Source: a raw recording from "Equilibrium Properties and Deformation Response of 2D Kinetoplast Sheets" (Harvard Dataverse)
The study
The authors film single purified kinetoplasts from Crithidia fasciculata, each a sheet of thousands of interlocked mitochondrial DNA rings, in microchannels, at equilibrium or while an electric field drives one into a constriction. The sample is cell-free: the object is neither a cell nor a vesicle.

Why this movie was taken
It is one of ten equilibrium recordings, made to study the sheets when nothing drives them. Grey is fluorescence of the DNA dye YOYO-1 (63x/1.4 oil objective). The channel is 2 µm deep and holds the sheet face-on to the camera; its walls are not visible. The loading voltage was off and no stimulus is recorded. There are 600 frames, 0.08 s apart, from 0 to 47.92 s, the first part of a 100 s recording. Each is the mean of 4 raw frames, so faster motion is blurred. Field 28.7 x 9.7 µm, 0.0577 µm per pixel after 3x enlargement and light smoothing; contrast is fixed, with no registration or bleach correction. Timing relies on the depositors' frame rate. Temperature is unknown.

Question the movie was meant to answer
With no field applied, do the position, orientation, outline and brightness pattern of the kinetoplast change over time, and if so how?

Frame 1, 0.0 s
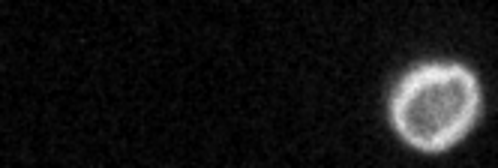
The object is one kinetoplast, the mitochondrial genome of *Crithidia fasciculata*, stripped of its cell. From other work, it is about 5,000 minicircles of roughly 2.5 kb, plus a few dozen much larger maxicircles, linked like chain mail. In the parasite, proteins condense this network into a small disk beside the flagellar basal body, where the maxicircles encode respiratory proteins and the minicircles mostly encode guide RNAs for editing their transcripts. Without those proteins, the DNA spreads into a soft, cup-like sheet held together by its links. No enzyme or motor should be acting here, so the recording asks what thermal motion alone does to the sheet's position, orientation, outline and DNA distribution.

At the start the sheet lies open and face-on, about 5 µm across, with a closed, slightly angular outline. YOYO-1 reports more DNA per projected area along the rim than in the center, which is dimmer but clearly stained, so the network spans the middle. A denser, more heavily linked edge and a cup wall seen partly end-on could both brighten the rim; one frame cannot separate them. The dim center is elongated obliquely and the rim is uneven, which may be a momentary bend or a lasting asymmetry.

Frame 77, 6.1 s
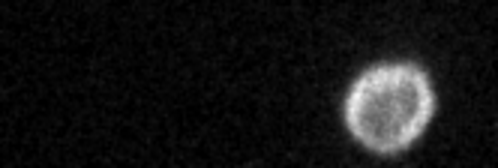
The kinetoplast is travelling along the channel as one linked body. It moves about 2.6 µm, half its own width, in 6 s, with hardly any net sideways movement. The displacement has the same direction in every roughly one-second interval. The sheet's own sideways jitter implies that diffusion would spread it only about 0.4 µm in this time. Slow residual buffer flow is therefore probably carrying it, although stage drift cannot be excluded because no fixed mark is visible.

Through 4.1 s the outline stays closed, as expected if the links hold. The thin center stays obliquely elongated, a broad DNA-rich rim lines one long side, and the sheet turns by no more than about 10°. From about 4.2 to 4.9 s the whole sheet dissolves into a featureless blur, then sharpens with the same flank broad again, so no DNA was lost. The blur develops within 0.3 s, when a sheet diffusing this slowly should move less than 0.1 µm; a focus shift is a likelier cause than an excursion in depth. From about 5.3 s the flank dims, and by 6.1 s the outline is crisp, the center rounder and the rim more even. Because this look follows the focus shift, it probably shows the same sheet at another depth rather than a relaxed bend. The flank and outer edge would then lie at different heights, as in a cup.

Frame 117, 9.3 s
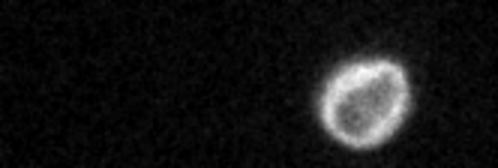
The kinetoplast keeps its bent, asymmetric shape while the depth at which it is seen changes. The rounder look at 6.1 s gives way by 6.6 s to a broad, DNA-rich flank with a nearly straight inner edge and an obliquely elongated center. The flank fades again from about 8.0 to 9.0 s, and is strong by 9.3 s on the same side. In each faded spell the outer edge stays crisp while the flank spreads and dims, and a few percent of the measured light is missing and then returns. That fits shifting focus better than repeated bending, and suggests that the flank sits at a different height from the rest of the rim, as part of a curved cup wall would. Because the focus changes alter the brightness pattern, small turns or bends cannot be judged reliably here.

Around 7.0–7.1 s the whole sheet blurs and dims, then sharpens by 7.7 s. It is a weaker version of the earlier blur, so a focus disturbance is again the likelier cause; it is not DNA loss.

The sheet moves another 1.4 µm along the channel, mostly before 7.7 s, then slows markedly. Any residual flow is therefore not simply steady, and diffusion could account for the slower part.

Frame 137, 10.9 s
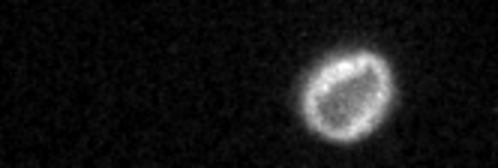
The kinetoplast drifts again while its bent shape persists. After barely moving until 9.5 s, it advances about 1 µm along the channel by 10.9 s, in small steps of the same direction. It also shifts 0.3–0.4 µm sideways, mostly after 10.1 s, so its path is no longer purely along the channel. The sideways step is plausible thermal diffusion for a confined sheet this wide. The lengthwise run is about five times the 0.2 µm that diffusion would typically produce in this time, so weak, uneven buffer flow is the likelier carrier.

The DNA-rich flank looks thinner at 9.8 s and broad again by 10.1 s, still on the same side. The sheet rocks by only several degrees, so it has no net turn. Its outline is rounder at 9.5 s and slightly more oblique by 10.9 s. This quick recovery, now in steady focus, supports a lasting bend or uneven DNA density, with slight thermal flexing superimposed. Brighter patches along the rim shift between frames; they are probably brief overlaps of DNA, or noise, rather than fixed clusters of rings.

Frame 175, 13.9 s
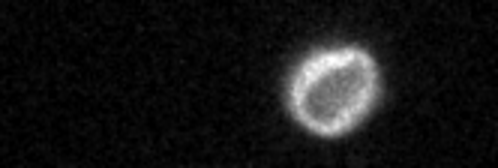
The kinetoplast keeps wandering and rocking without turning over or losing its bent shape. It moves about 0.9 µm along the channel in 3 s, in small steps that nearly all point the same way. It also shifts about 0.4 µm sideways by 12.4 s, partly drifts back by 13.4 s, and ends with a net shift of about 0.3 µm. Thermal diffusion accounts easily for the sideways wander, but would typically spread the sheet by less than 0.3 µm, so the lengthwise advance again favors weak flow.

The DNA-rich flank stays on the same side throughout. From 12.4 to 12.9 s, the flank lies closer to the channel axis; by 13.4 s it is oblique again, and remains so at 13.9 s. The outline and the bright rim turn together by roughly 10° and back, so this is mainly small in-plane rocking of a sheet that holds its shape. There is no net rotation and no sign of rearranged links.

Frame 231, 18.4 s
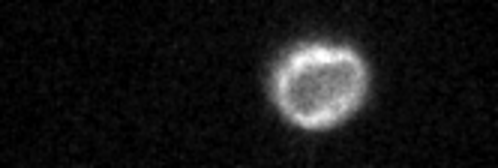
The kinetoplast makes its clearest in-plane swing so far, then partly returns. From 13.9 to about 17 s the long inner edge of the DNA-rich flank turns by roughly 25° toward the channel axis, and the angular outline turns with it by the same amount. By 18.4 s both have come about 10° back. Such lockstep turning means the sheet rotates nearly as a rigid body, which rotational diffusion could do. A smaller change of shape accompanies it: the oval is slightly longer around 16–17.7 s, with an axis ratio near 1.2 instead of 1.1, and rounder at 18.4 s. Slight flexing or tilt could cause that.

The flank brightens by only a few percent around 17 s, perhaps because slightly more DNA overlaps there. A very shallow dent shows beside one end of the flank. The same flank stays DNA-rich, supporting a lasting asymmetry.

The sheet barely moves lengthwise until 15.4 s, then shifts about 0.8 µm along the channel; sideways it shifts about 0.3–0.4 µm overall. Diffusion explains the sideways part. The slow spell shows that any flow is uneven, but the later advance is still larger than diffusion would usually give.

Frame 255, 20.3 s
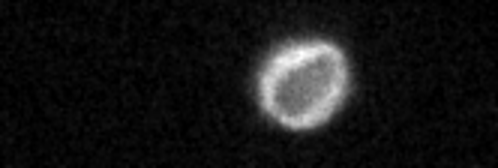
The kinetoplast completes the return swing that had begun by 18.4 s, so the reorientation was a reversible fluctuation, not a step toward turning over. The inner edge of the DNA-rich flank, the long axis of the thin center and the outline all tilt away from the channel axis together, by roughly 15°. The sheet therefore rotates back nearly as a rigid body, to almost the orientation it had at 13.9 s. Rotational diffusion has no memory of a starting angle, so this return is probably chance. The outline becomes slightly rounder and the center more open by 20.3 s, a small flexing on top. The shallow dent beside the flank is faint and turns with the sheet.

The sheet also moves about 0.9 µm along the channel in 1.9 s, with little sideways shift. The small steps all run the same way and add up to about four times what diffusion would typically give, which favors weak buffer flow.

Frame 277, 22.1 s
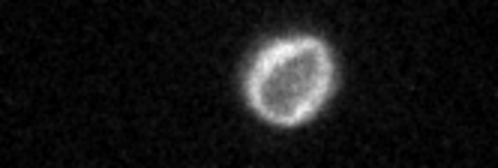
The kinetoplast keeps flexing slightly about the same oblique axis while it drifts on. It rounds slightly and its thin center opens at 20.6 s. The DNA-rich flank is then broad again, with a nearly straight inner edge, through 21.8 s, and by 22.1 s it has thinned a little and the center lies slightly more steeply across the channel. The opposite rim also has a straight, bright stretch, clearest at 20.9 and 22.1 s, roughly parallel to the flank. Two facing DNA-rich sides would fit a cup wall curling inward along both, more strongly on one, though uneven DNA density could contribute.

The sheet moves about 0.8 µm along the channel and 0.25 µm sideways, the sideways part mostly after 21.2 s. The lengthwise path now totals roughly 8 µm in 22 s. That is about ten times what the sheet's own sideways jitter predicts for diffusion alone, so weak, uneven buffer flow is probable, unless the stage itself drifted.

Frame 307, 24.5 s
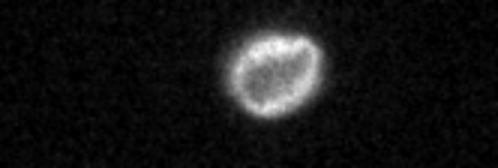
The kinetoplast again turns its DNA-rich flank toward the channel axis, in a halting swing much like the one around 16 s. It hesitates near its starting angle until 23.3 s. By 24.1–24.5 s the flank's inner edge lies about 15° closer to the channel axis, and the outline has turned by the same amount, so the swing is mainly in-plane rotation of a sheet that keeps its shape. Rotational diffusion is a sufficient cause.

A very shallow dent is again visible in the outer edge beside one end of the flank at 24.5 s. It has turned with the sheet and sits at the same place as the dent seen around 18 s, so it probably marks a lasting fold or notch in the network. Its depth is below what this microscope resolves, so whether it deepens and relaxes cannot be told.

The sheet also moves about 0.9 µm along the channel, fastest after 24.1 s, and 0.3–0.4 µm sideways. The lengthwise direction is unchanged, fitting the weak residual flow already suspected, with diffusion superimposed.

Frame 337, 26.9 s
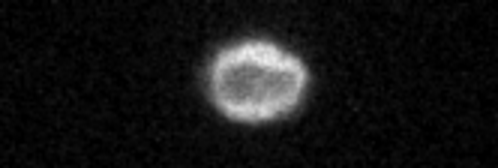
The kinetoplast carries its reorientation further than in any earlier swing, and nearly all of it is in-plane rotation of an already bent sheet. The inner edge of the DNA-rich flank swings from oblique to nearly parallel with the channel axis by 25.3–25.7 s, then tips slightly past it by 26.9 s: about 23° since 24.5 s, and about 40° since 22 s. The angular corner of the outline beside the flank shifts the same way by the same amount, to within a few degrees, as features on a turning body would. Rotational diffusion could do this without any driving force, although uneven flow could help.

Little bending is needed. The oval lengthens slightly, and the shallow shoulder beside the corner, clear at 26.1–26.5 s, lies at the same place on the edge as the dent seen before the turn. A lasting fold or notch carried round with the network explains it better than an edge that smooths out and dents again.

The sheet also moves about 1 µm along the channel, always the same way, again fitting weak flow, and about 0.4 µm sideways, mostly after 25.7 s.

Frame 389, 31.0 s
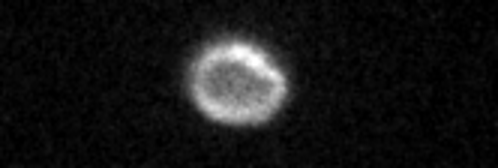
The kinetoplast keeps turning in its plane instead of returning as it did after the swing around 16 s. It turns another 10° or so by 28–29 s, then holds roughly steady to 31.0 s, with the inner edge of the DNA-rich flank now well past the channel axis. The outline and its corner turn with the flank to within a few degrees, so the sheet is rotating nearly as a rigid body. Rotational diffusion is the simplest cause.

Its shape changes little. The flank narrows by less than a tenth of a micrometer around 30.3–31.0 s, with hardly any gain in brightness, and the facing rim's bright stretch persists throughout. Such small changes are slight thermal flexing or noise; no new fold forms. The shallow shoulder beside the corner stays in the same place on the edge, as a lasting feature of the network would.

The sheet moves about 1.1 µm along the channel, pausing at 28.2–29.0 s, still in the direction of the suspected flow. Its sideways shift of about 0.2–0.3 µm largely reverses, as diffusion would allow.

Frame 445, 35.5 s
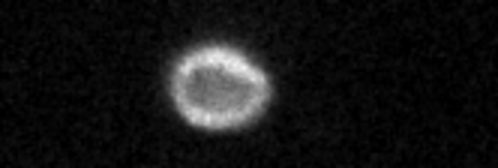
The kinetoplast turns a little further, then begins to come back. The DNA-rich flank and the outline rotate together by another 5° or so by about 32–33.5 s. That is the furthest orientation reached so far, some 55° from where the sheet lay at 13.9 s. They then ease back by roughly 10° by 35.5 s. A slow wander that stops and reverses is expected of rotational diffusion, which has no preferred end point.

The shape is nearly constant. The sheet is an oblique oval with two DNA-rich sides roughly parallel, most elongated around 33.3 s and slightly rounder by 34.8 s, as if the cup wall leaned inward along both sides. Flank and facing rim each vary in brightness by only a few percent, so slight flexing or tilt is enough, with no DNA loss.

The sheet moves about 1 µm along the channel, mostly after 32.6 s, still in the suspected flow direction. Sideways it wanders by nearly 0.5 µm and comes partly back, well within diffusion.

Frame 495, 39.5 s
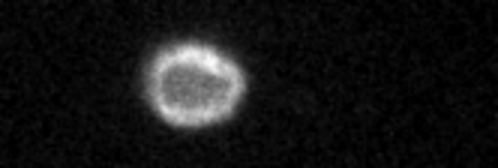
The kinetoplast rocks around the orientation it had reached by 35.5 s, while its drift becomes quite even. It moves about 1.4 µm along the channel in 4 s, advancing at every step in the same direction as before, with only about 0.2 µm of sideways shift. The lengthwise path now totals roughly 14 µm without a sustained reversal, which strengthens the case for weak residual buffer flow with diffusion superimposed. The cause of such a flow cannot be seen here.

The flank and the outline turn together by several degrees one way by 36.9 s, swing back by more than 10° at 37.5 s, and end at 39.5 s about 5° from where they began. This is in-plane rocking, fast but within what rotational diffusion allows. The sheet lengthens slightly along the channel around 38.2 s, with the corner at the flank's end a little sharper, then rounds again; slight thermal flexing would explain that. The bright flank and the shallow shoulder beside it persist, again favoring a lasting asymmetry in the network or its curvature.

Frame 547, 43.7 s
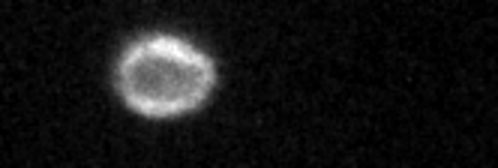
The kinetoplast keeps drifting and rocking slightly about the same orientation, with no net turn. It moves roughly 1.7 µm along the channel in the usual direction: about 1.1 µm by 41.6 s, then little until 43.0 s, before advancing again. The lengthwise path is now nearly 16 µm, and this uneven progress still fits weak residual flow with diffusion superimposed. The sheet also shifts about 0.4–0.5 µm sideways, mostly before 41 s, plausible as diffusion.

Around 40.9 s the DNA-rich flank and the outline lie about 6° closer to the channel axis, and by 43 s they have turned back together. At the same time the shape flexes a little: the flank is narrower by about 0.15 µm at 40.9 s and mostly recovers by 43.7 s, while the outline is roundest near 42.3 s and then slightly elongated again. Thermal flexing of the cup wall, or a small tilt, probably accounts for this. The facing rim also stays bright, consistent with two inward-leaning sides of one intact network.

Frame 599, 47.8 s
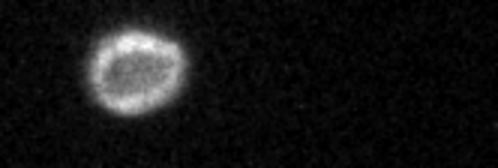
The kinetoplast now reverses part of the turn it made around 23–33 s. The DNA-rich flank and the outline hold their orientation until about 44.4 s, then swing haltingly back together by about 15° by 47.8 s, bringing the flank's inner edge closer to the channel axis. Because both turn by the same angle, this is in-plane rotation of a sheet that keeps its shape, and it fits rotational diffusion, which has no preferred direction. The shallow shoulder beside the flank's corner is visible again at 47.8 s, at the same place on the edge as before, supporting a persistent fold or notch.

The sheet pauses until 44.4 s, then moves about 1.5 µm along the channel at a fairly even pace, with about 0.3 µm sideways. The lengthwise path now totals about 17 µm, always the same way, so weak residual flow remains the likelier main carrier.

Across 48 s, position and orientation change most. Outline and rim pattern, followed on the turning sheet, change little: the closed outline, thin center, bright flank and notch all persist. Thermal rotation and slight flexing of one linked, lastingly asymmetric network could explain this without relinking.

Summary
The kinetoplast is a cell-free sheet of linked mitochondrial DNA rings. With no enzymes expected to act, its links hold it together while thermal motion moves, turns and slightly flexes it. It stays closed, face-on and 5–6 µm wide for 48 s, with a DNA-rich rim and a thinner, stained center.

It travels about 17 µm along the channel without sustained reversal, but only about 2 µm sideways. Its sideways jitter gives a diffusion coefficient near 0.013 µm²/s, which predicts about 1 µm in 48 s, so weak residual buffer flow probably carries it, with diffusion added. The outline and the bright flank turn in lockstep: roughly 25° and back between 14 and 20 s, then about 55° from 23 to 33 s, then about 30° back by 47.8 s. In-plane rotation of a nearly rigid shape therefore dominates, and its random-walk character fits rotational diffusion. On the turning sheet the rim pattern hardly changes; flexing is slight. This fits one lastingly asymmetric shape, without relinking.

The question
Yes for position and orientation; outline and brightness pattern change only slightly. The sheet crosses much of the field between 0.0 and 47.8 s. Its flank is oblique at 0.0, 13.9 and 22.1 s, well past the channel axis around 33 s and nearer to it again by 47.8 s. Outline and rim brightness give the same turning angle within a few degrees, and a fixed pattern that turns with the sheet accounts for about nine tenths of the rim's variation after 10 s. What remains is modest: the oval's axis ratio varies between about 1.1 and 1.2 (20.6, 33.3 s), and flank width by about 0.1 µm (40.9 s). The strong changes before 9.3 s, with whole-sheet blurs near 4.5 and 7.1 s and a faded flank around 5.5 and 8.5 s, are probably focus shifts. Lengthwise drift cannot be split fully into flow and stage motion, as no wall or fixed mark is visible. Three other sheets recorded without a field moved only about 1.5–3.5 µm net in 48 s, so this drift is unusual. Projection cannot separate DNA density from curvature.

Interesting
1. One flank stays DNA-rich through all the turning. It could mark permanently uneven linking or curvature, perhaps inherited from network growth or division. The fading of the flank when focus shifted hints that it lies at a different height, favoring curvature. Dried *C. fasciculata* networks are also thicker at the periphery (PMC6029474), so density may contribute. I am confident that the flank persists, not of its cause. Three-dimensional imaging of many sheets, or atomic force microscopy of flattened ones, could separate the two. Other sheets in the dataset carry their own, different lasting folds.

2. A very shallow dent or shoulder recurs beside this flank (18, 24.5, 26, 47.8 s), always at the same place on the turning sheet, suggesting a lasting fold or notch in the edge. I am fairly confident of the site; its depth is below optical resolution, so whether it flexes is unknown. Longer recordings at higher resolution would test it, as would comparing sheets after mild topoisomerase II or restriction digestion.

3. Two facing sides are often DNA-rich (22.1, 33.3 s). Inward-leaning walls are the simplest reading. In living trypanosomatids, replication enzymes sit at two opposite sites, but in *C. fasciculata* the copied minicircles are reattached around the whole circumference, unlike in *T. brucei* (PMC10719067). Replication stage is therefore a weak explanation for two bright sides. Labeling gapped minicircles with terminal transferase, in kinetoplasts from synchronized cells, could test it.

